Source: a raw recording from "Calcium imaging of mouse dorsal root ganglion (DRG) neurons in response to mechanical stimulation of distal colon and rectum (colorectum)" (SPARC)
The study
The authors set out to characterise how colorectal sensory neurons respond to acidic hypertonic solution and inflammatory soup, and where these neurons lie among thoracolumbar and lumbosacral DRGs. Mechanical stimuli (distension, mucosal shear) were given before the chemicals.

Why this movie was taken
It is one of many routine recordings across ganglia, mice and stimuli, not chosen for its content. It shows the L5 DRG of a female mouse (18.5 weeks, zymosan group), ex vivo and still connected to the colorectum. VGLUT2 sensory neurons express GCaMP6f (brighter when calcium rises); widefield. The stimulus, read from the file name, is fluid flow along the colorectal lining; onset times are not recorded. "Lyr2" probably means a second focal layer. Only a small share of a ganglion's neurons serve the colon. Top: fluorescence, reduced in size. Bottom: same field, aligned, each spot's rise over baseline relative to its surroundings (black none, white 6%), lightly smoothed; it hides field-wide changes, and movement, focus shifts, debris or dust can light it up. 175 frames, about 35 s (timing from this mouse's other recordings); one frame in 12 kept, so brief events can be missed. Scale not recorded.

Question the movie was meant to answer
Do any neurons in this ganglion change calcium during mucosal shear, and if so which and when?

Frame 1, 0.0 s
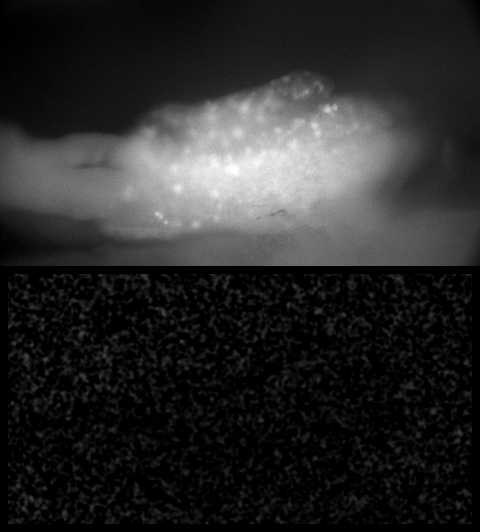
This L5 ganglion holds the cell bodies of sensory neurons whose axons run out to skin, muscle and viscera and centrally toward the spinal cord. In mice, colorectal afferents are known to concentrate in thoracolumbar ganglia and around L6–S1, while L5 serves mainly the hindlimb, so few or no responders would be unsurprising here. Fluid shear along the mucosa can open mechanically gated channels in fine endings, directly or through signals from the epithelium. If the resulting spikes reach the soma, voltage-gated calcium channels open there and GCaMP6f brightens within a fraction of a second, then fades over about a second or more as calcium is cleared. The zymosan group was probably included because gut inflammation can sensitise these endings.

The neurons look quiet at this moment. Discrete round somata crowd the ganglion's upper margin, with a few near its lower edge, and a nerve or root continues from one end; the diffuse central glow is probably out-of-focus cells and axons. Steady brightness in some somata may reflect strong GCaMP expression, sharp focus or high resting calcium, so it does not show firing. The rise-over-baseline map contains only fine grain spread equally across tissue and bath, with no soma-sized spot: noise, not local calcium entry.

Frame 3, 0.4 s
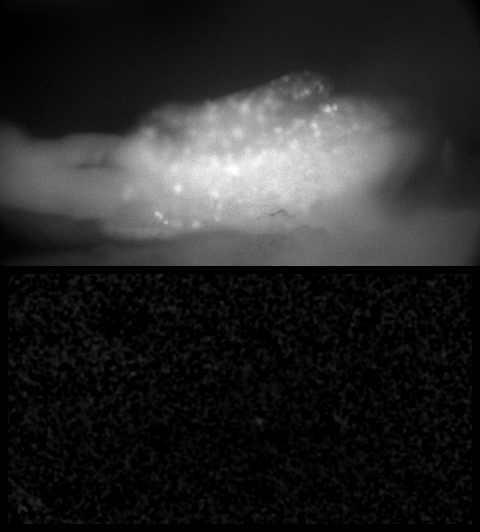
The ganglion still shows no clear calcium response 0.4 s in: the resolved somata along the upper margin and near the lower edge keep their brightness, and none stands out in the rise-over-baseline map. One faint speck within the central glow, with a weaker streak farther along the ganglion away from the nerve, sits slightly above the grain. A neuron beginning to fire could look like this, since a few spikes raise somatic calcium only slightly and out-of-focus light from neighbours dilutes the signal. However, similarly faint streaks appear in a corner outside the ganglion, so slight movement or a focus shift is at least as likely. A real response should grow, or fade over about a second, in a soma-sized spot.

The overall grain is weaker than at the start across tissue and bath alike, so it does not report calcium leaving neurons. This quiet cannot yet be called insensitivity to shear, as flow may not have begun.

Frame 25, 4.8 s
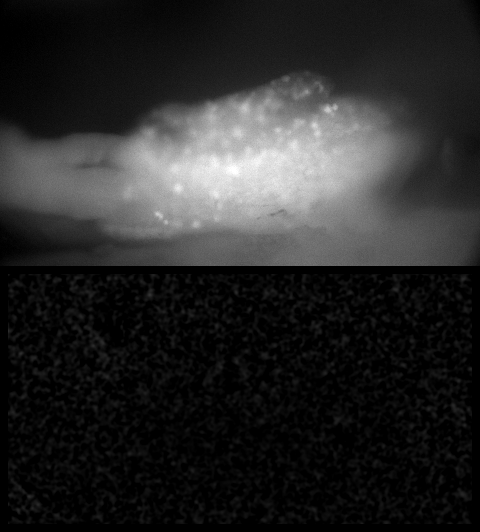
A pinpoint site in the central glow, toward the end away from the nerve, is slowly gaining fluorescence. It cannot be told from its surroundings at the start, begins to brighten at about 1.5 s and is roughly 4% brighter by 4.8 s, while the tissue around it holds steady. A short burst would lift GCaMP6f within a fraction of a second, so a climb over seconds suggests calcium building up through low, continuing firing or slow entry. The site is smaller than a resolved soma, however, so a small particle coming into focus is not excluded. The rise-over-baseline map hides this early climb because its baseline comes from the whole recording.

The speck present at the start, nearer the middle of the glow, has mostly faded by 2 s. It is slightly elongated and lies on a tissue edge, at a place that also lights up during tissue shifts in another recording of this ganglion, so movement explains it better than spikes.

No resolved soma brightens and holds above the grain, and the faint patch in the bath above the nerve, where there are no sensory somata, is probably noise or stray light. A link to shear cannot be made.

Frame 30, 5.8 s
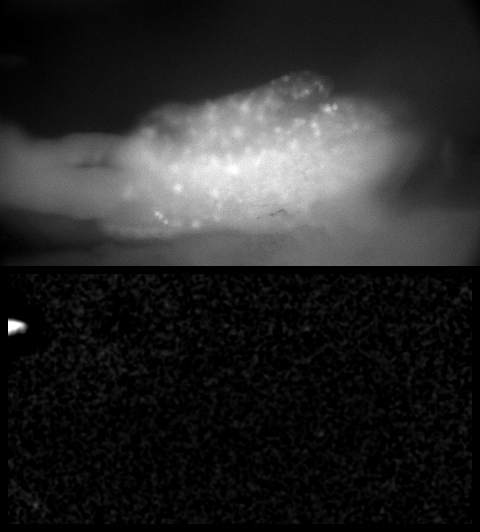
The pinpoint site in the central glow, toward the end away from the nerve, keeps brightening and is close to 5% above its starting level by 5.8 s, enough to show faintly in the rise-over-baseline map. Its surroundings stay level, so the gain is local; slow calcium build-up in a small cell or part of a cell is possible, but a tiny particle coming into focus is not excluded. The resolved somata stay quiet.

The one strong signal, above 6%, comes from the bath beyond the nerve, where there are no sensory cell bodies. It starts at the edge of the field at about 5.4 s and reaches further inward by 5.8 s, matching a faint smudge in the fluorescence. A firing soma would brighten in place with a fixed, rounded outline, so this is most likely out-of-focus debris or a tissue fragment drifting in, its percentage inflated by the dim background. The dark zone around it comes from subtracting the surroundings, not from falling calcium.

Such drift probably means that fluid around the ganglion is moving, but it cannot show that flow has begun along the colorectal lining.

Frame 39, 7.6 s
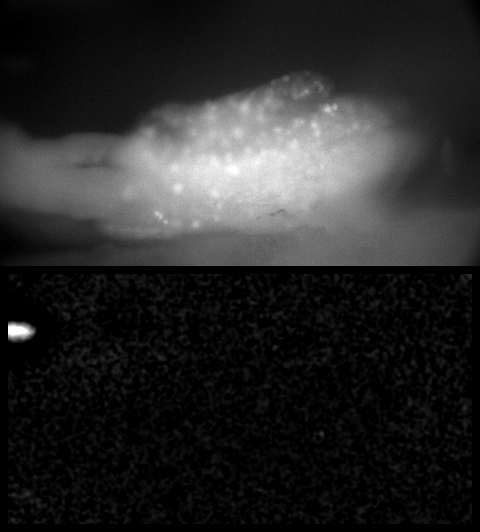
The pinpoint site in the central glow, toward the end away from the nerve, stops climbing at about 6.4 s and holds roughly 5% above its starting level through 7.6 s. A single burst of spikes would already be fading, so a neuronal source would need low, continuing firing or a lasting rise in resting calcium. Its place and outline stay fixed and its neighbours do not change with it, which argues against tissue texture sliding past. It is smaller than a soma, so its identity stays open. None of the resolved somata along the upper margin or near the lower edge brightens and holds above the grain.

The bright object in the bath shrinks back toward the field edge by 6.8 s, then extends further in by 7.6 s. This back-and-forth corrects my reading of simple inward drift: it is probably a loose or tethered tissue fragment swaying in moving fluid. It says nothing about firing, or whether shear has begun.

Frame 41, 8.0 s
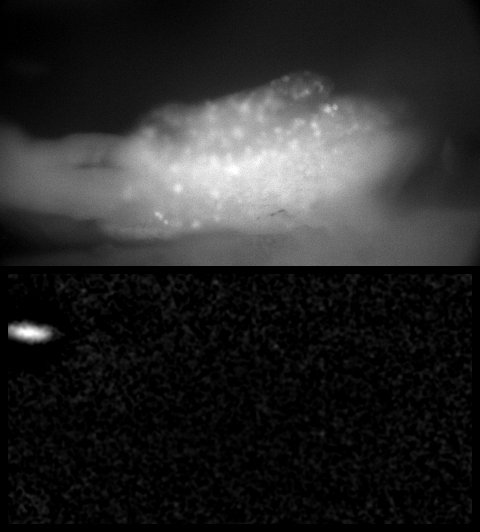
The ganglion's resolved somata stay quiet through 8.0 s: none along the upper margin or near the lower edge brightens above the grain, so there is still no sign of shear-evoked spikes reaching these cell bodies.

The pinpoint site in the central glow keeps the raised level it reached at about 6.4 s. Its small flicker in the rise-over-baseline map is no larger than the grain, so it does not report calcium being cleared. If the site is neuronal, calcium entry and clearance are roughly balanced there.

The bright object in the bath moves further inward, and its brightest part now lies inside the field rather than at the edge. This favours a loose fragment carried in by moving bath fluid over one tethered just outside, although its earlier retreat shows that the motion is not steady. It reports nothing about calcium, and whether flow has started in the colorectum remains unknown.

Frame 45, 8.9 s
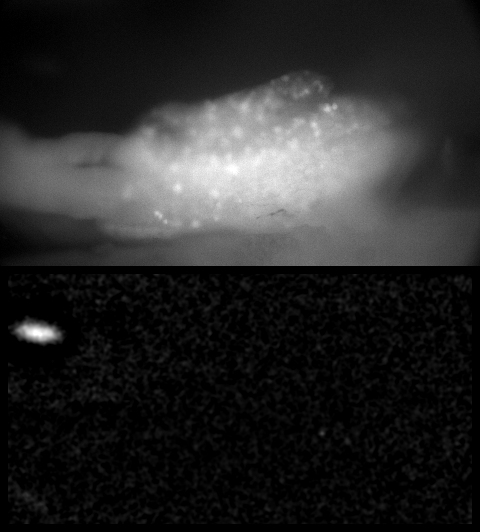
A second compact site, a few soma widths beyond the pinpoint one and farther from the nerve, brightens briefly by about 1% at 8.2–8.6 s and is fading by 8.9 s. A few spikes in a deep neuron could give so small a rise and fall. It lies in smoothly graded tissue with no sharp edge to slide past, so movement is a weaker explanation, but one event this faint is not secure.

The pinpoint site itself holds its raised level, about 5% above the start, without a further climb. The resolved somata along the upper margin and near the lower edge hold their brightness, so sustained firing has not reached any of them in this focal layer.

The bright object in the bath moves in and out again, and its whole elongated outline lies inside the field by 8.9 s. This further favours a loose fragment in moving fluid, and it still does not time the shear.

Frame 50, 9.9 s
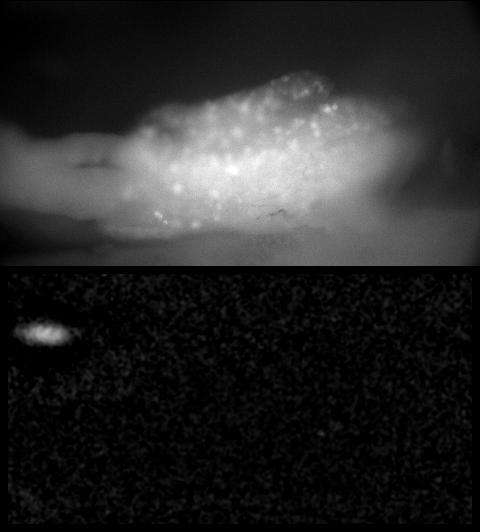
The pinpoint site in the central glow stays raised, roughly 5% above its starting level, through 9.9 s. It has now held this level for more than 3 s. A few spikes would give a GCaMP6f signal that fades within a second or so, so a neuronal source would need low, continuing firing or a lasting rise in resting calcium. Its fixed outline and level surroundings argue against a shift in tissue position; a small particle remains possible. The neighbouring site has sunk back into the grain, as a brief, weak burst would.

No resolved soma brightens above the grain, so no shear-evoked firing is visible among the sharply focused cells.

The fragment in the bath creeps further inward while becoming dimmer and longer. A neuron clearing calcium would fade in place, so this probably reflects the fragment turning or leaving focus. Shear onset remains unknown.

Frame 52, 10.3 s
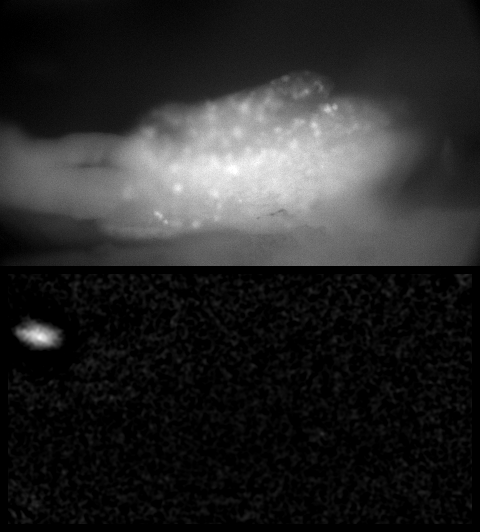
The ganglion's resolved somata show no calcium response through 10.3 s: none along the upper margin or near the lower edge brightens above the grain. If shear has begun, it has not driven enough firing in these cells to be seen in this focal layer. The pinpoint site in the central glow keeps its raised level; its slight weakening in the rise-over-baseline map stays within the noise and is not evidence of a neuron clearing calcium.

The fragment in the bath shortens, tilts and brightens again within 0.4 s, while its inner end draws back toward the field edge. This supports turning or refocusing as the reason it dimmed earlier, and shows that its inward creep was not a steady drift. It is probably rocking in moving bath fluid, which says nothing about flow inside the colorectum.

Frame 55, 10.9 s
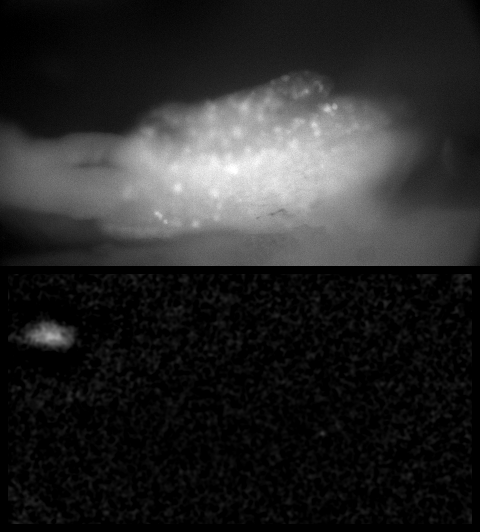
The ganglion's resolved somata still show no calcium response through 10.9 s: none along the upper margin or near the lower edge brightens above the grain, so no shear-evoked firing has become visible in them.

The pinpoint site in the central glow stays at the same place and level. Its persistence rules out random noise. A slight tissue shift should also change neighbouring edges, and they hold steady, so a local source is likelier: prolonged, low calcium elevation in a small cell, or a small fluorescent particle, since the site is smaller than a soma.

The fragment in the bath moves inward again while dimming and broadening, as expected if it is turning or leaving focus. It still gives no timing for flow in the colorectum.

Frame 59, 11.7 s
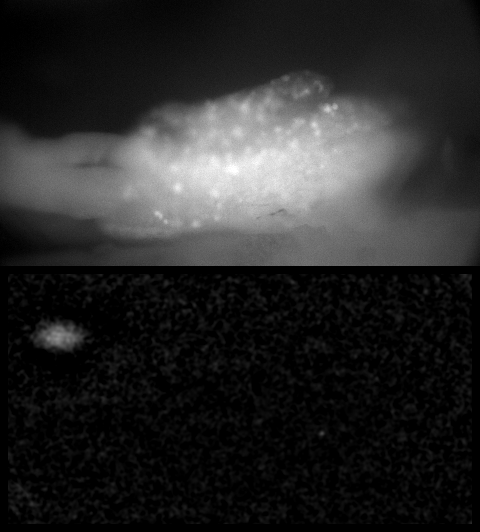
The ganglion's resolved somata still show no clear calcium response through 11.7 s: none along the upper margin or near the lower edge brightens above the grain. Shear, if it has begun, has not produced visible firing in these cells.

The pinpoint site in the central glow remains about 5% above its starting level. It looks briefly like a slanted streak in the rise-over-baseline map at 11.1–11.3 s, but noise next to so weak a signal can do this, and its overall brightness does not change. It therefore neither gains nor loses the case for a neuron holding slightly raised calcium.

The fragment in the bath moves further inward, clear of the field edge, growing rounder and dimmer. It is probably still turning or leaving focus, and gives no timing for colorectal flow.

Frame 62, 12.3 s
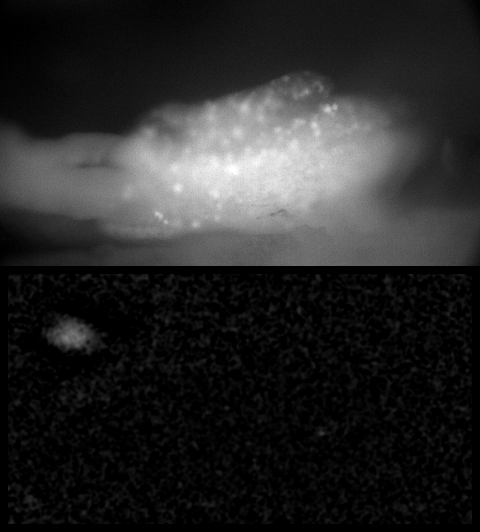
The ganglion's resolved somata stay quiet through 12.3 s: none along the upper margin or near the lower edge brightens above the grain, so shear-evoked firing, if any, remains below what these cells reveal.

The pinpoint site in the central glow keeps its raised level. The tissue moves very slightly at about this time, yet the site's brightness does not follow, which weakens the case for texture shifting in position. It has not climbed within a soma-sized outline either, so a low, lasting calcium rise in a small or partly hidden cell remains only one reading; a particle is another.

The fragment in the bath continues inward and tilts, still probably carried and turned by moving fluid. It gives no timing for flow in the colorectum.

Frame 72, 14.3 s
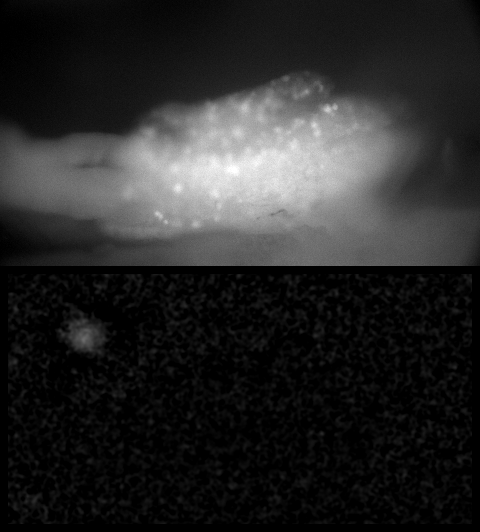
The ganglion's resolved somata show no calcium response through 14.3 s: none along the upper margin or near the lower edge brightens above the grain. Any shear-evoked spikes reaching these cells are therefore too few, or in cells too deep or too blurred, to detect in this focal layer.

The pinpoint site in the central glow begins to dim from about 13 s, but by 14.3 s it has lost only about a fifth of its gain. That is far slower than GCaMP6f fading after a burst, so if this is a neuron, its calcium is still being topped up or cleared slowly.

The edge in the central glow that was bright in the first second brightens again by about 1% around 12–13 s, elongated along the tissue boundary, while the ganglion shifts slightly. This is probably movement, not firing.

The fragment in the bath creeps further inward, becoming rounder and dimmer, probably as it turns or leaves focus. It still does not show whether flow has begun in the colorectum.

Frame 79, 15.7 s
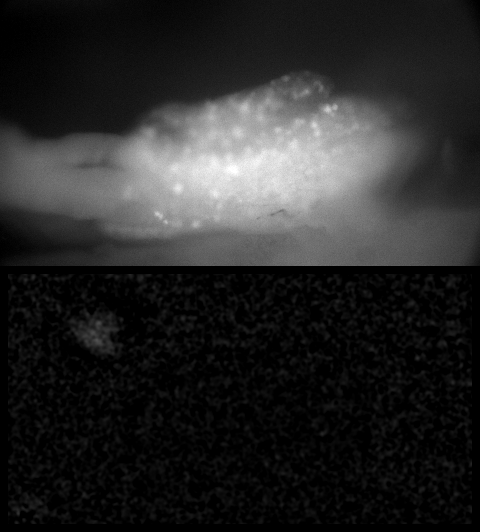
The ganglion's resolved somata show no calcium response through 15.7 s: none along the upper margin or near the lower edge brightens above the grain. Any firing that shear has evoked in them is still below what this focal layer can reveal. The pinpoint site in the central glow is fainter in the rise-over-baseline map but has not gone: it remains about 4% brighter than at the start. If it is a neuron, calcium there is still raised after some 10 s, which would need continuing low firing or slow clearance.

The fragment in the bath creeps further inward and dims, changing from a rounded patch to a broader, slanted and uneven one. A cell clearing calcium would fade within a fixed outline, so this is probably still turning or leaving focus. A faint patch in the dim corner below the nerve lies outside the ganglion and is probably noise or stray light. Neither shows whether flow has begun in the colorectum.

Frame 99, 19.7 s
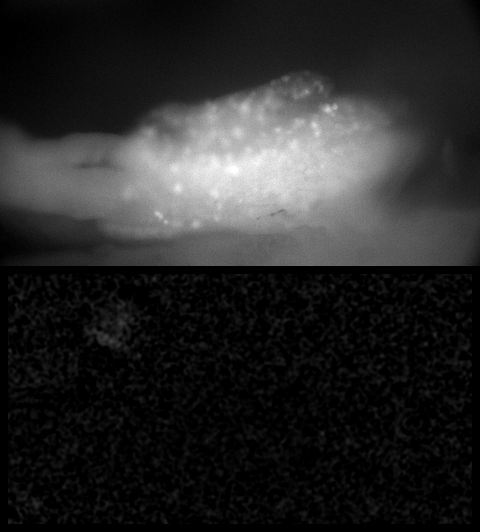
The compact site beyond the pinpoint one, away from the nerve, brightens again by about 1% near 16.5–17 s, at the same place as its brief rise at 8.2–8.6 s. A fixed place and a second small, slow-fading event make a deep neuron firing a few spikes more likely than noise or movement, although the rise is small. The pinpoint site itself stays raised, about 4% above its starting level.

The resolved somata show no response through 19.7 s. Neurons driven repeatedly by flow should build up somatic calcium and stay bright across several of these frames, so sustained firing in the sharply focused cells is unlikely. A rapidly adapting afferent that fires only a few spikes as flow starts could still be missed, and flow may not have started.

The fragment in the bath moves slowly further inward while dimming and becoming patchy, probably still leaving focus or turning. Faint streaks along the nerve's edge at 19.7 s are barely above the grain; a slight shift of that edge or noise explains them better than calcium entering axons.

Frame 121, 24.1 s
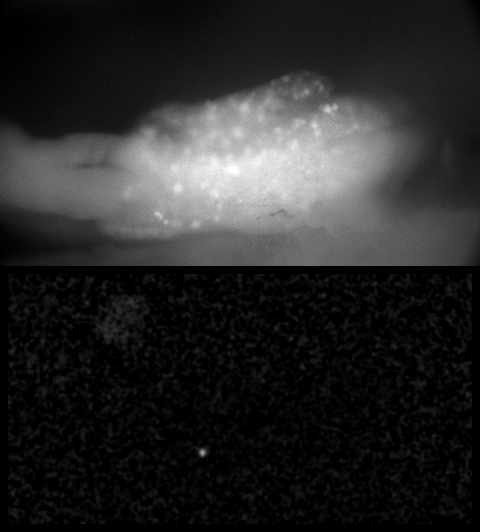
Two neurons now take up calcium, about 0.7 s apart, the first convincing responses in this movie. The first lies at the upper margin, just beyond the bright somata at the cleft. Its GCaMP6f signal starts at about 20.3 s, gains most of its 6–7% within about half a second, holds from 20.7 to 21.1 s and is back near the grain by about 21.9 s. This sharp rise and fast fade within a compact, fixed, slightly elongated outline fits a brief burst of spikes.

The second lies in the lower ganglion, toward the nerve. It is barely detectable at 21.1 s, builds up over about 1.5 s to 5–6%, stays high from 22.5 to 23.7 s and is slightly weaker at 24.1 s. The slow build-up and plateau suggest repeated firing. Neither cell is conspicuous at rest, probably because its resting signal is low; the second cell's compact outline argues against great depth.

The sharper somata show no matching change, which argues against movement or focus shift. Two cells active so close together fit a shared stimulus, but with shear onset unrecorded, spontaneous firing remains possible. The bath fragment merely drifts and blurs.

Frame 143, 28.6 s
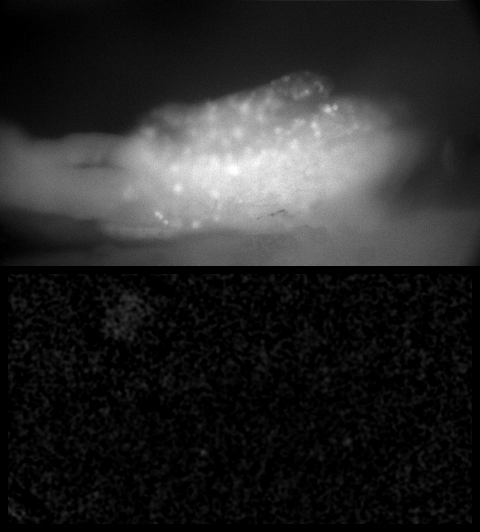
The responding neuron in the lower ganglion has stopped firing strongly and is clearing its calcium. Its signal falls in place from 24.1 s, is less than half its peak by 25.5 s and about a fifth by 26.4 s. This smooth decline within a fixed, rounded outline fits pumps and exchangers removing calcium as GCaMP6f releases it, and strengthens the case for a real response. A second, much smaller rise of about 1% follows at 27.5–28.6 s, probably from a few further spikes before calcium had fully returned to baseline.

The compact site deeper in the ganglion, away from the nerve, brightens again at 26.7 s, peaks at about 2% near 27.1 s and is still raised at 28.6 s. This is the largest of its repeated rises at one place, after those near 8.4 and 16.7 s. A neuron firing short bursts is now the likelier reading, because the blurred tissue there has no sharp edge to shift and little movement occurs. Bouts this far apart look more like spontaneous or intermittent firing than one response to flow.

The lower neuron's decline could mean adaptation, flow stopping or a spontaneous burst ending; without stimulus timing these cannot be separated. The resolved somata stay quiet.

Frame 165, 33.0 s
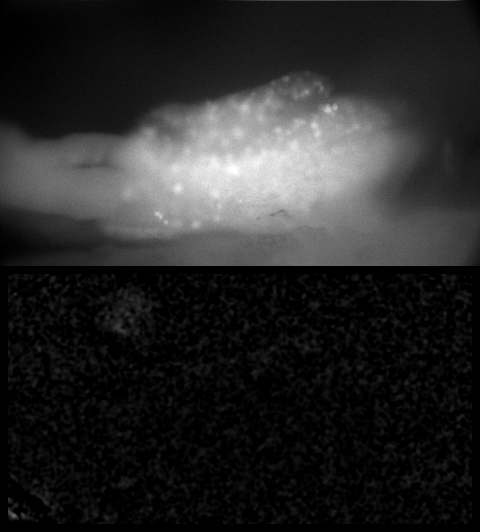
The ganglion is returning to quiet. The neuron in the lower ganglion, last raised at 28.6 s, is near the grain by 29.4 s with at most a slight residue, and shows no second sustained bout of firing through 33.0 s. The site deeper in the ganglion, away from the nerve, brightens slightly once more at about 29.0 s and is lost by 30.2 s. Its bout lasted some 3 s with small ups and downs, as repeated short bursts in a weakly labelled or deep neuron would. The pinpoint site in the central glow keeps fading slowly and has lost nearly half its early gain. No resolved soma brightens.

A slight tissue shift probably explains the other faint changes: streaks along the upper margin near the cleft, and a flattened smudge at the lower edge near the nerve at 33.0 s. The corner patch below the nerve now lies beside a dark band, as a displaced tissue edge would, which makes movement likelier than my earlier noise or stray-light reading. The lower neuron's silence could follow adaptation, the end of flow or a spontaneous burst.

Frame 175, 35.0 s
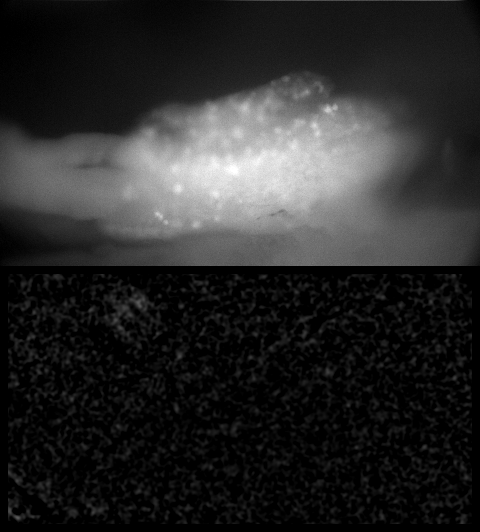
The ganglion stays quiet to the end of the recording at 35.0 s. The neuron that responded in the lower ganglion does not brighten again, so its calcium has stayed near baseline for over 5 s, and the flattened smudge at the lower edge is gone by 33.4 s, too brief and weak to count as firing. Faint specks near the upper margin at 35.0 s, one by the bright somata at the cleft, are no stronger than the grain, which rises across tissue and bath alike and therefore reports noise rather than calcium entry. The pinpoint site in the central glow ends still slightly brighter than it began. The bath fragment just lingers, broad and dim.

Overall, this focal layer shows two convincing calcium responses, one brief at the upper cleft (20.3–21.7 s) and one longer in the lower ganglion (about 21–26 s), a probable weak neuron with repeated small rises, and one slow brightening of uncertain origin, while most neurons stay silent. Such sparse activity is expected if few L5 cells serve the colon. Single bouts without known flow timing cannot establish that shear drove them; repeated, timed stimulation of the same cells would.

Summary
Mucosal flow can open mechanically gated channels in colorectal afferent endings. If the resulting spikes reach the DRG soma, calcium enters there and GCaMP6f brightens, fading as calcium is cleared.

In this L5 ganglion most neurons stayed quiet for all 35 s. Two responded convincingly. A neuron at the upper cleft rose by 6–7% within about half a second from 20.3 s and was back near baseline by about 21.9 s, as after a brief burst. A neuron in the lower ganglion, toward the nerve, was first detectable at about 21 s, built up to 5–6% by 22.5 s, held to 23.7 s and fell to about a fifth by 26.4 s, with a small further rise at 27.5–28.6 s; this suggests repeated firing. A deeper site, away from the nerve, brightened by 1–2% near 8.4, 16.7 and 27–29 s, probably a neuron firing short bursts. A pinpoint site near it brightened by about 5% from 1.5 to 6.4 s, held to about 13 s and then faded slowly, losing about half its gain; slow calcium elevation or a small particle could explain it. The strongest signal, in the bath from 5.4 s, was probably drifting debris, not a neuron.

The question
The movie answers this partly. Two neurons clearly change calcium: one at the upper cleft (20.3–21.7 s) and one in the lower ganglion (21–26 s), each within a fixed, compact outline while the sharper somata hold steady. The deeper site is a probable responder; the pinpoint site's identity is open.

Whether shear drove any of these is not answered, since flow onset is unrecorded and the two main responses did not repeat. Their near-coincidence suits a common stimulus, and both sites stayed silent in this mouse's distension recording of the same layer, as mucosal afferents should. However, in earlier recordings only 7 of 791 lumbosacral colorectal afferents lay in L5 and all seven answered noxious distension, not flow (PMC6513768), so spontaneous firing remains a serious alternative. The deeper site's scattered rises fit spontaneous or intermittent activity better than one flow response. Nor does silence prove that the other cells are insensitive: brief or deep signals could be missed, and most L5 neurons probably do not serve the colon.

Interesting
1. Both responding neurons were inconspicuous at rest, while the brightest somata showed no response. Bright cells may have high sensor expression or raised resting calcium, or simply not innervate the colon, so choosing cells by brightness could miss responders. The contrast is clear, its cause uncertain. Nerve stimulation or high potassium would test whether bright cells can respond; retrograde colonic tracing would identify colon afferents.

2. The two neurons began about 0.7 s apart but behaved differently: one gave a burst lasting about a second, the other a build-up and plateau lasting about 5 s. If flow drove both, they could be rapidly and slowly adapting afferents. I am confident of the time courses, not of the cause; slow calcium clearance could lengthen the second. Soma recording during repeated, timed shear would separate these. Colonic inflammation is known to increase coupling among satellite glia around DRG neurons (PMC4602093), but these cells lie far apart, so direct coupling is unlikely.

3. The pinpoint site changed over many seconds, much more slowly than a GCaMP6f transient after a few spikes. Continuing low firing or slow calcium release could do this, but the site is smaller than a soma, so confidence in a neuron is low. Imaging it at higher magnification, and with calcium entry or spikes blocked, would tell a cell from a particle.

